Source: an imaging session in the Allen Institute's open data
# Visual cortex behind a squinting, wandering eye

For almost a quarter of this hour, the mouse narrowed its eye so far that the eye tracker mostly failed. Its visual cortex kept seeing. Neurons answered small squares on the screen as strongly as before, and the population as a whole was more active than with the eye open.

A much less conspicuous act mattered more. When the eye turned sideways by about eight degrees, the population's response to a film became only half as repeatable. Half an hour of elapsed time did much less. The recorded tissue also happened to straddle the cortical image of a stimulus edge, and small eye movements carried cells on and off that stimulus. Some of what looks like unreliability in these neurons is thus a report of a retinal image that has moved, although most of their variability has other sources.

## The circuit and the experiment

The primary visual cortex holds a map of the retina. Signals from the thalamus arrive mainly in layer 4 and pass up to layers 2 and 3. Each excitatory neuron responds to a small region, its receptive field, and often to one orientation of edge within it. Inhibitory neurons weigh that input against the surrounding scene, and the animal's state sets the strength of the response.

This session followed excitatory neurons 242 to 322 micrometres deep, roughly where layer 3 meets layer 4, in a female mouse about six and a half months old. The cells carried the calcium indicator GCaMP6s, which brightens after firing. Six planes were each imaged six times a second. Many cells appeared in more than one plane, so 1,342 outlines reduced to 881 neurons. Below, percentages of fluorescence are changes relative to resting brightness, and "activity" is firing inferred from fluorescence.

The mouse was head-fixed, free to run and had no task. It saw drifting gratings, either across the whole screen or within a patch. It also saw sparse light and dark squares, photographs, five minutes of grey, and a 30-second film shown 30 times in two blocks. Angles assume the protocol's usual sizes, 9.3 degrees for a square and 30 degrees for the patch.

The film detectably drove 78% of the neurons, 42% distinguished among gratings, and 27% had a receptive field that the squares could map. The film owes much of its lead to repetition. Judged on eight showings, as each grating was, it drove only about a third of the cells.

## 1. The cells see through a squint

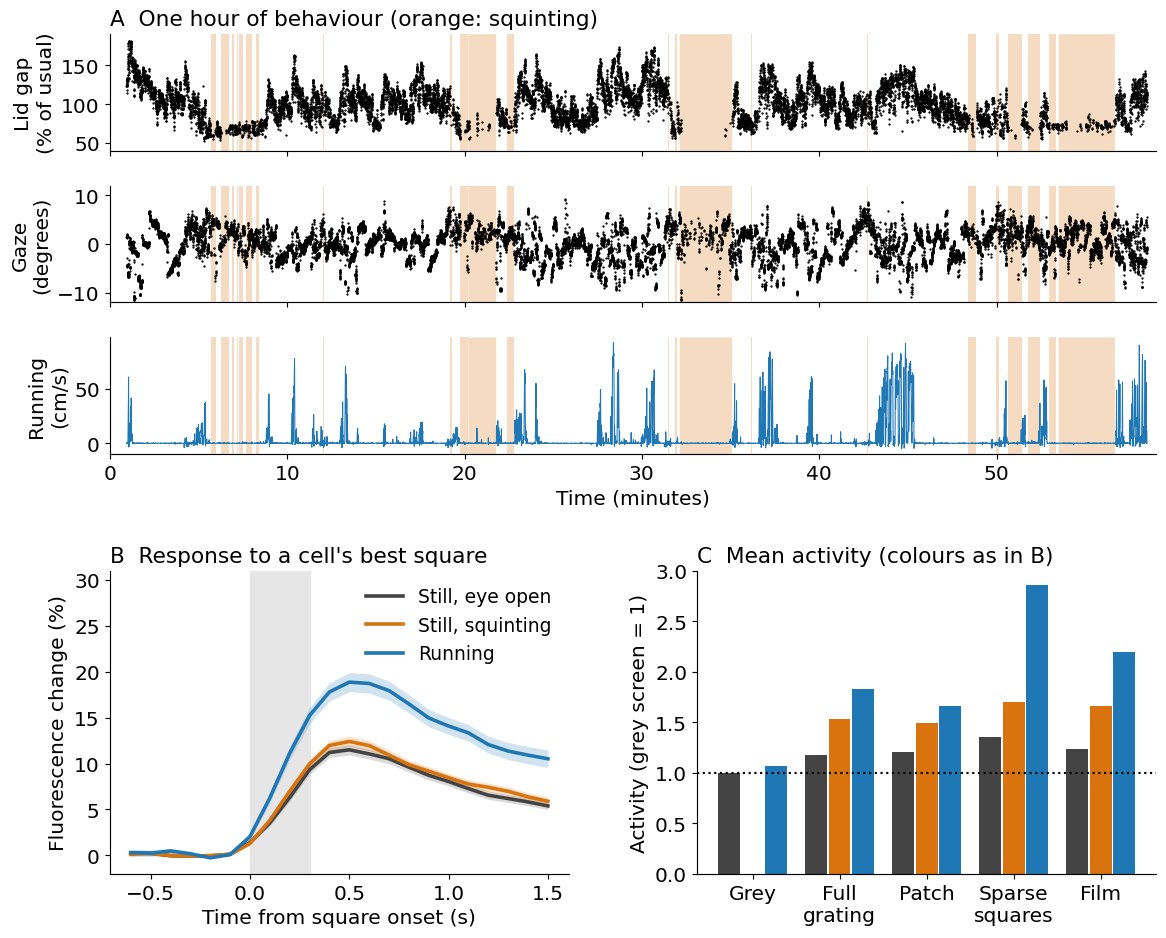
Squinting took up 13 minutes, mostly in four long episodes (panel A). It is inferred from the eye tracker, which failed more often as the lids closed. In the few frames still measurable during these episodes, the gap between the lids was about 70% of its usual resting width, and the camera could still locate the pupil about half the time. The mouse hardly ran at these times.

The neurons lost little or nothing. A cell's best square raised its fluorescence by an average of 9.2% when the mouse sat with its eye open, and by 10.2% when it squinted (panel B). The ratio was 1.11, with a 95% interval of 0.89 to 1.37. Even when the camera could not find the pupil at all, the response was 9.0%. One second of population activity identified which of the film's 30 seconds was playing on 88% of occasions during squinting, against 92% with the eye open.

More surprisingly, mean activity was 24 to 34% higher during squinting, for each of the four stimuli that allowed a comparison (panel C). About four cells in five shared the rise. Only resting periods were compared, so running cannot explain it. Pupil size, measurable for only a tenth of the squinting time, showed no consistent change. The squint came early in some stimulus blocks and late in others, and the rise held within blocks, which argues against slow drift. The rise also survived full subtraction of the neuropil, the glowing mesh of axons and dendrites around each cell.

Four episodes are thin evidence, although the same episodes placed at random times gave as large a rise in only about 1% of cases. The cause is a guess. The lids may shade the periphery while leaving these cells' line of sight clear, and so relieve the suppression that a large scene exerts. But activity also rose with the small patch, which has no patterned surround to hide. An irritated eye, and an alertness that the pupil does not reveal, would fit as well. In either case, a mouse with partly closed lids had a fully responsive patch of cortex.

## 2. Running amplifies what the eye supplies

The mouse ran for 16% of the session. Running raised the response to a cell's best square from 9.2% to 15.5%, a factor of 1.7 (interval 1.4 to 2.0). Compared with open-eyed rest, mean activity doubled during squares and photographs. It rose 1.8-fold during the film and 1.4- to 1.6-fold during gratings. On the grey screen it rose by only 7%.

The probable mechanism is a change of gain through neuromodulators and local inhibitory cells. The pupil widened during running, so movement and arousal cannot be separated here. The extra activity did not make the film easier to identify: accuracy during running was 85%.

The weak effect on grey is unexpected. In other work, running excited such cells almost as much on a grey screen as during gratings, and lost most of its effect only in darkness (Pakan and colleagues, 2016, eLife). Here the grey-screen figure rests on only 35 seconds of mostly slow running. When only large calcium transients are counted, grey also shows a rise, of 1.4-fold, against 1.5- to 3.4-fold with stimuli. Running therefore did more when there was a pattern to see, but this session does not show that it needs one.

## 3. Receptive fields travel with the eye

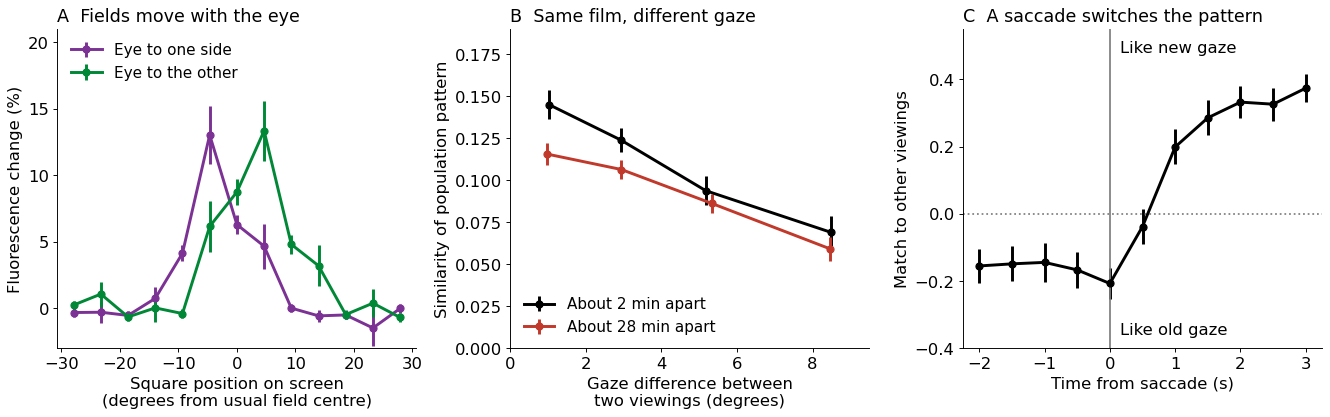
The eye made at least 214 saccades, the quick jumps that shift gaze. They came at least twice a minute at rest and ten times a minute during running, and the eye often held its new position for many seconds.

The receptive fields went with it. Between the quarter of trials with the eye furthest to one side and the quarter with it furthest to the other, the fields of 185 cells moved 6.8 degrees horizontally across the screen (panel A). That is a large step for these cells. Their most responsive zone was only about 11 degrees wide at half height, including the width of the square itself.

Allowing for eye position improved the prediction of responses on separate trials in 73% of mapped cells. The share of variance explained rose from 3.3% to 4.4%, whereas eye positions taken from the wrong times lowered it to 2.3%. The fields followed the eye in the same way at rest and during running, and in both mapping blocks.

This is what wiring fixed to the retina predicts. It also supplies the ruler for gaze in this account, since the eye camera had no angular calibration. By that ruler a typical saccade was about 5 degrees, and gaze stayed within a 10-degree range for nine tenths of the time. Because the ruler comes from the fields themselves, the session cannot show whether they follow the eye completely or only in part.

## 4. One glance changes the film response more than half an hour does

Two viewings of the same second of film evoked only weakly similar patterns across the cells. With the mouse at rest and gaze matched to within 2 degrees, the patterns from viewings a few minutes apart correlated at 0.145. When gaze differed by more than 7 degrees (about 8.5 on average), the correlation was 0.069. With gaze matched but 28 minutes between viewings, it was 0.116 (panel B above). Half an hour thus cost about as much as turning the eye by 3 or 4 degrees.

The change came with the saccade. Beforehand, the population resembled other viewings made with the old direction of gaze. Within about a second afterwards, it resembled viewings made with the new one (panel C). The shift went this way for 36 of 39 large saccades that led to a sustained change of gaze.

The effect depended on what was in the picture. For a given second of film, the population pattern predicted eye position on a separate viewing with a correlation of 0.74. The rule learned from a moment five or more seconds away managed only 0.13 to 0.32. A general signal of eye position, or a displacement of the tissue, should have carried over between scenes, so these can explain only a small part. Differences in pupil size and running did not account for the effect either.

The likely mechanism is simple: a shift approaching the width of a field's most responsive zone puts a different piece of the scene into it. Full-screen gratings, which look much the same from any direction of gaze, should then be less affected, and they were. Five degrees of gaze difference cost 12 ± 9% of pattern similarity for full-screen gratings, 35 ± 2% for the film and 43 ± 9% for the patch (± one standard error).

Large differences in gaze were uncommon, however. Two viewings in the same block typically differed by 2 or 3 degrees, and only one pair in twenty by more than 7. Overall, gaze explained only about 3% of a cell's variability from one viewing to the next. The rest is unexplained here, and some of it is measurement noise.

Other work shows that changing behavioural state can pass for drift in the visual code (Sadeh and Clopath, 2022, eLife), and that film responses drift over weeks in ways eye movements do not explain (Marks and Goard, 2021, Nature Communications). Here a 20% loss of similarity remained between blocks after gaze was matched. It could be true drift, but the mouse also squinted through much of the second block.

## 5. The edge of a stimulus runs through the population

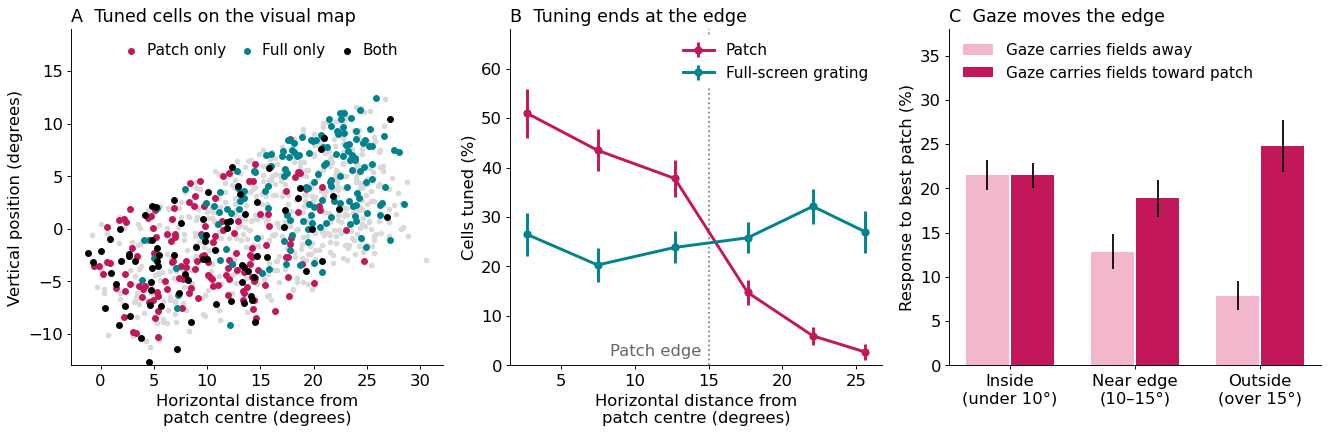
Across the whole population, the patch and the full-screen grating seemed equally effective: 218 cells were tuned to one and 229 to the other, meaning that they distinguished among directions or stripe widths. Only 81 were tuned to both. The equal totals conceal two opposite situations.

The cells' positions on the visual map spanned about 25 degrees horizontally, from the centre of the patch to well beyond its rim (panel A). Each cell is placed by its location in the cortex, and individual fields scatter by about 6 degrees around that position. Among 412 cells within 15 degrees of the centre, 43% were tuned to the patch and 23% to the full screen. Among 279 cells more than 20 degrees away, the figures were 5% and 30% (panel B). Full subtraction of neuropil barely changed these fractions.

Inside the patch, a larger stimulus gave a smaller response. The mouse ran three times as much during the patch as during the full screen, but the difference held when it sat still with its eye open. While the grating was on, the patch then raised mean activity 52% above the grey-screen level, and the full screen raised it by only 6%. Averaged over all the inner cells, the response to a cell's best grating was halved, from 9.8% to 4.9%, and three quarters of tuned cells favoured the patch. The patch won both early and late in the session, although the order of presentation was reversed. This is surround suppression. In other work it depends partly on somatostatin-expressing inhibitory cells, which pool excitation from a wide stretch of layers 2 and 3 (Adesnik and colleagues, 2012, Nature). Those cells were not recorded here.

At the rim, the eye decided which cells took part (panel C). The 41 patch-tuned cells placed beyond the nominal edge responded with 7.9% when gaze carried their fields away from the patch. They responded with 24.8% when gaze carried their fields about 6 degrees closer. Cells well inside gave 21.5% in both cases, and the outer region's responses to full-screen gratings hardly changed (20% and 19%). A general rise in arousal would not single out one border for one stimulus.

Even the outermost cells felt the patch, despite their lack of tuning. At open-eyed rest they were 40% more active during it than during grey. This too depended on gaze: the rise was 20% with their fields carried away from the patch and 65% with them carried toward it. The rim probably reached the fringes of their fields, or drove neighbours that excite them.

One observation does not fit this tidy picture. In the same resting state, the full screen raised activity in the outermost cells by 42%, far more than in the inner cells. Suppression may vary across this small territory, but the outer cells also lay in the brightest part of the image and gave cleaner signals.

## 6. The population follows actions and gives no clear warning of them

In the second before 24 starts of running, mean fluorescence was only 0.3 ± 0.3% above its earlier level. In the first two seconds of running it rose by about 2%, with an increase at 21 of the 24 starts.

Saccades were followed by a smaller rise, about 0.5%, which peaked half a second later and occurred even when the mouse was otherwise still. Most saccades swept a pattern across the retina, so part of this may be visual. The rise was detectable in 84 cells, but in fewer than 20 after full neuropil subtraction, where chance would give about 9. Both population rises shrank about five- to sixfold under that subtraction, so much of the signal is shared with the surrounding fibres.

The direction of a saccade could be read with 75% accuracy from the change in the population afterwards, but not from any change beforehand (52%, where chance is 50%). Electrical recordings have shown that the pulvinar, a thalamic nucleus, sends this area a direction-specific signal that begins shortly before each saccade (Miura and Scanziani, 2022, Nature). Six images a second cannot resolve so brief a lead. The direction signal here is also suspect. Much of it appeared with no delay and darkened some cells as it brightened others, as a small movement of the brain would. It should not be taken as evidence of a motor command reaching these cells.

## 7. Grating preferences are steady and carry little memory of the last trial

Cells tuned in the first grating block largely kept their preferred orientation. The median change was 12 degrees over 45 minutes for full-screen gratings (82 cells) and 9 degrees over 35 minutes for the patch (87 cells). In both cases 85% stayed within 30 degrees. Among all tuned cells, early and late trials differed no more than two random halves of the trials did.

The previous grating at first seems to matter greatly. In 239 cells, a near-preferred grating raised fluorescence by 9.4% when it followed a poorly matched one, but by only 4.1% when it followed another near-preferred one. Yet the same deficit appeared when the second grating was one the cell ignored. It was the fading calcium signal from the earlier response. With that allowed for, the second response was 1.00 times its usual size (interval 0.86 to 1.17), and inferred firing showed no loss either.

Any selective fatigue caused by two seconds of stimulation was therefore small, or had recovered during the one-second pause. Steady preferences are what one expects if orientation tuning rests on an established arrangement of inputs. In this one mouse, over this one hour, the cells kept their preferences. Running changed how strongly they responded, and the position of the eye changed which of them had something to respond to.

